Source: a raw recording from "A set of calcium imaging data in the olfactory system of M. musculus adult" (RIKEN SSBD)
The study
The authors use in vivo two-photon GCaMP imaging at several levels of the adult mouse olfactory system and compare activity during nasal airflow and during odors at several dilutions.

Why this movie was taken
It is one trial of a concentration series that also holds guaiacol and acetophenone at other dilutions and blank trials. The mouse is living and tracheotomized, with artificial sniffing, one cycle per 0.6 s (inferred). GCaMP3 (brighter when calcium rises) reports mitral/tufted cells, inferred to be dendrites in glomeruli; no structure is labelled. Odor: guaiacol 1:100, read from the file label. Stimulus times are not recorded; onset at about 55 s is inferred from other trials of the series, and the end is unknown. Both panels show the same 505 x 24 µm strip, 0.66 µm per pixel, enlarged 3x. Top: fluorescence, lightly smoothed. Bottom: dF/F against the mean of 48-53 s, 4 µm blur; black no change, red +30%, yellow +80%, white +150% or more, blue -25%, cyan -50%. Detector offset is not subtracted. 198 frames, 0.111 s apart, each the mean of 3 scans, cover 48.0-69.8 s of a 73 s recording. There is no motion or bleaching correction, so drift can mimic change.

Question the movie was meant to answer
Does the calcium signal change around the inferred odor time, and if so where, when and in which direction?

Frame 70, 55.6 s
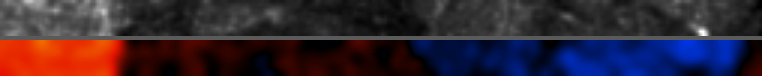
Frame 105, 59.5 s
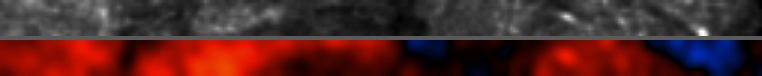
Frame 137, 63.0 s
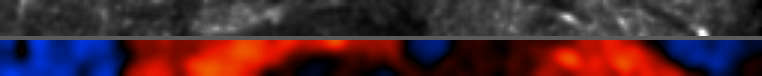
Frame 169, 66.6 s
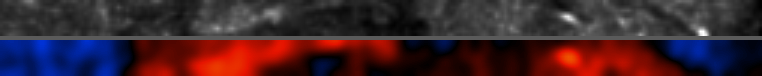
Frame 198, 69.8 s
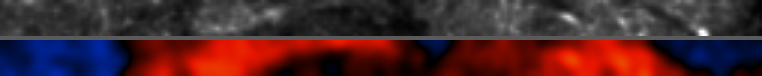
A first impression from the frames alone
One glomerulus passes from strong excitation through adaptation to a lasting signal below baseline. Seen: the whole neuropil is strongly raised at 55.4-57.3 s, fades to near baseline by 60.4 s, and is uniformly lowered from 61.6 s to the end behind a sharp border. The notes measured about +66% at peak and -14 to -23% later, with the sniff rhythm reduced and then partly regrown. Established: adaptation of sensory input, presynaptic inhibition and local interneurons can all lower mitral/tufted calcium, and inversion after odor offset has been reported in mouse glomeruli (cited in the notes). Inference: losing odor drive only returns the signal to baseline, so airflow-driven calcium has probably been removed too. Exhausted sensory input predicts the shrunken rhythm. Blank-trial drift of about -7% accounts for only part of the late drop.

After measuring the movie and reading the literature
Strongly excited glomerulus dips below rest after odor
In one mouse, a glomerulus (a relay knot in the smell system) that a strong odor had excited fell below its resting signal when the odor probably ended and followed each puff of air more weakly for several seconds, and three other glomeruli strongly excited by a second odor also dipped, while the first glomerulus recovered within about two seconds when that second odor had merely silenced it.

The cause cannot be tested with these movies: there is one animal, one trial per condition and one indicator. What follows is what is seen, then what is inferred.

The first glomerulus to answer guaiacol 1:100 (G1) rises to +66% in single frames, declines over successive sniffs to about +4% at 60.6 s, falls to -17% by 61.8 s and stays between about -12 and -20%. The sniff rhythm shrinks from 7.7% to 3.1% and partly returns to 4.9%. The observation is confirmed. The last fall is a step at the odor offset inferred from the acetophenone trials, a detail the first reader missed.

Could processing have made it? Averaging three scans leaves about 5.4 frames per sniff and weakens the rhythm equally before and after. Blur and colour display do not create the sign: the gray panel agrees. The baseline is only 48-53 s and the excerpt ends at 69.8 s, so slow drift before and later recovery are unseen; blank drift could supply up to about 6% of the late level. Shift, contrast and raised neighbours argue against focus and bleaching.

The other movies help. Acetophenone silences G1 without exciting it, to about -24% with little rhythm, and in 2 of 2 trials G1 recovers within 1-2 s. In the same trials strongly excited glomeruli dip after offset. Of 8 strongly excited ROI-trials whose response ended, 6 undershoot; the two that do not are a dim region with almost no resting rhythm. Rhythm loss is clear in 5 of those 6 and persists to 66-70 s in 4. So, in this strip, the after-effect tends to follow a glomerulus's own excitation.

Several results limit this. Rhythm ratios vary from 0.65 to 1.70 within baseline. Rhythm falls with mean level even in unexcited cases, so it adds no independent proof and may partly reflect indicator nonlinearity. Depth does not follow peak (p 0.09). Two unexcited cases reach -6 to -8%, overlapping the weakest undershoot. In guaiacol 1:100 neighbours stay excited to the end, so lingering odor and continuing lateral inhibition may contribute.

Loss of some airflow-driven signal is therefore likely in G1. Whether it comes from sensory-neuron adaptation, inhibition inside the glomerulus or mitral/tufted adaptation is open. Post-odor inversion in mitral/tufted glomeruli is already in print (PMC13066794), as is peripheral habituation (PMC4585128). What may be new is narrow: the weaker airflow rhythm after excitation, set beside prompt recovery after pure suppression in the same glomerulus. The source paper could not be found.

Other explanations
Bleaching, focus, drift: 5% as sole cause. Blank at most -9%, structure kept, neighbours up, step at inferred offset. May add up to 6% late.
Lasting lateral inhibition with lingering guaiacol: 25% as sole cause in Gua100. For: G2 (+26 to +34%) and G4 (+19 to +25%) stay raised, and G1's rhythm stays phase-shifted. Against: Gua2700 G2 is +10% with G1 only -6%; acetophenone undershoots occur with no visible ROI more than a few percent up; lateral-type suppression of G1 by acetophenone ends in 1-2 s, 2 of 2. Glomeruli outside the strip are unseen.
Inhibition inside the glomerulus, or intrinsic mitral/tufted adaptation, rather than sensory-neuron adaptation: 40-45%, a version of the main account, not separable here.
Indicator nonlinearity: cannot explain the low mean, but a flatter GCaMP3 response at low calcium could produce part of the smaller rhythm; amplitude follows level in several unexcited cases. Not separable.
Receptor-level inhibition by residual low-dose guaiacol: under 10%. For: G1 first dips -9% in Gua2700. Against: it then rises.

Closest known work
Nearest: PMC13066794 (opened). Same: two-photon calcium from mitral/tufted dendrites, 5 s odors including acetophenone; glomeruli excited during odor are suppressed afterwards, inverted pattern lasting seconds or more; mechanism open. Differs: awake, freely breathing; no airflow-rhythm measure in the passages read. Left as new: only the rhythm measure under artificial sniffing and the same-glomerulus comparison with suppression by another odor.
PMC8474650 (opened): output adapts more than input; 18/500 glomeruli change polarity over repeated pulses. Differs: not a post-odor airflow measure.
PMC4585128 (opened): 30 s odor habituates glomeruli for minutes, attributed to periphery. Differs: tests later odor responses.
PMC8059884 (opened): suppressed calcium usually matched by lower glutamate. Differs: post-odor state not its focus.
PMC13116878 (opened): basal glomerular activity, airflow-driven in part. Differs: not this event.
PMC11908152, PMC5719977 (opened): word searches gave nothing on undershoot.

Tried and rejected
Depth scaling with peak: rho -0.35, p 0.09, not supported; rhythm ratio with peak rho -0.46, p 0.02, but points are not independent. An earlier correlation on clipped values was replaced. Rhythm loss as independent evidence: rejected, it follows level. Phase-correlation registration failed, replaced by a shift search. The x 405-420 strip as neutral reference: discarded because it responds; the far-right dim strip changes by +1 to -3% late in Gua100 but up to +20% in other trials, so it is not a clean reference. Streak in G1 at 62-64 s: 1 of 5 movies, not interpreted. The blank is not fully clean: G2 rises +13% and G5 falls to -15% in it, perhaps residual odor.

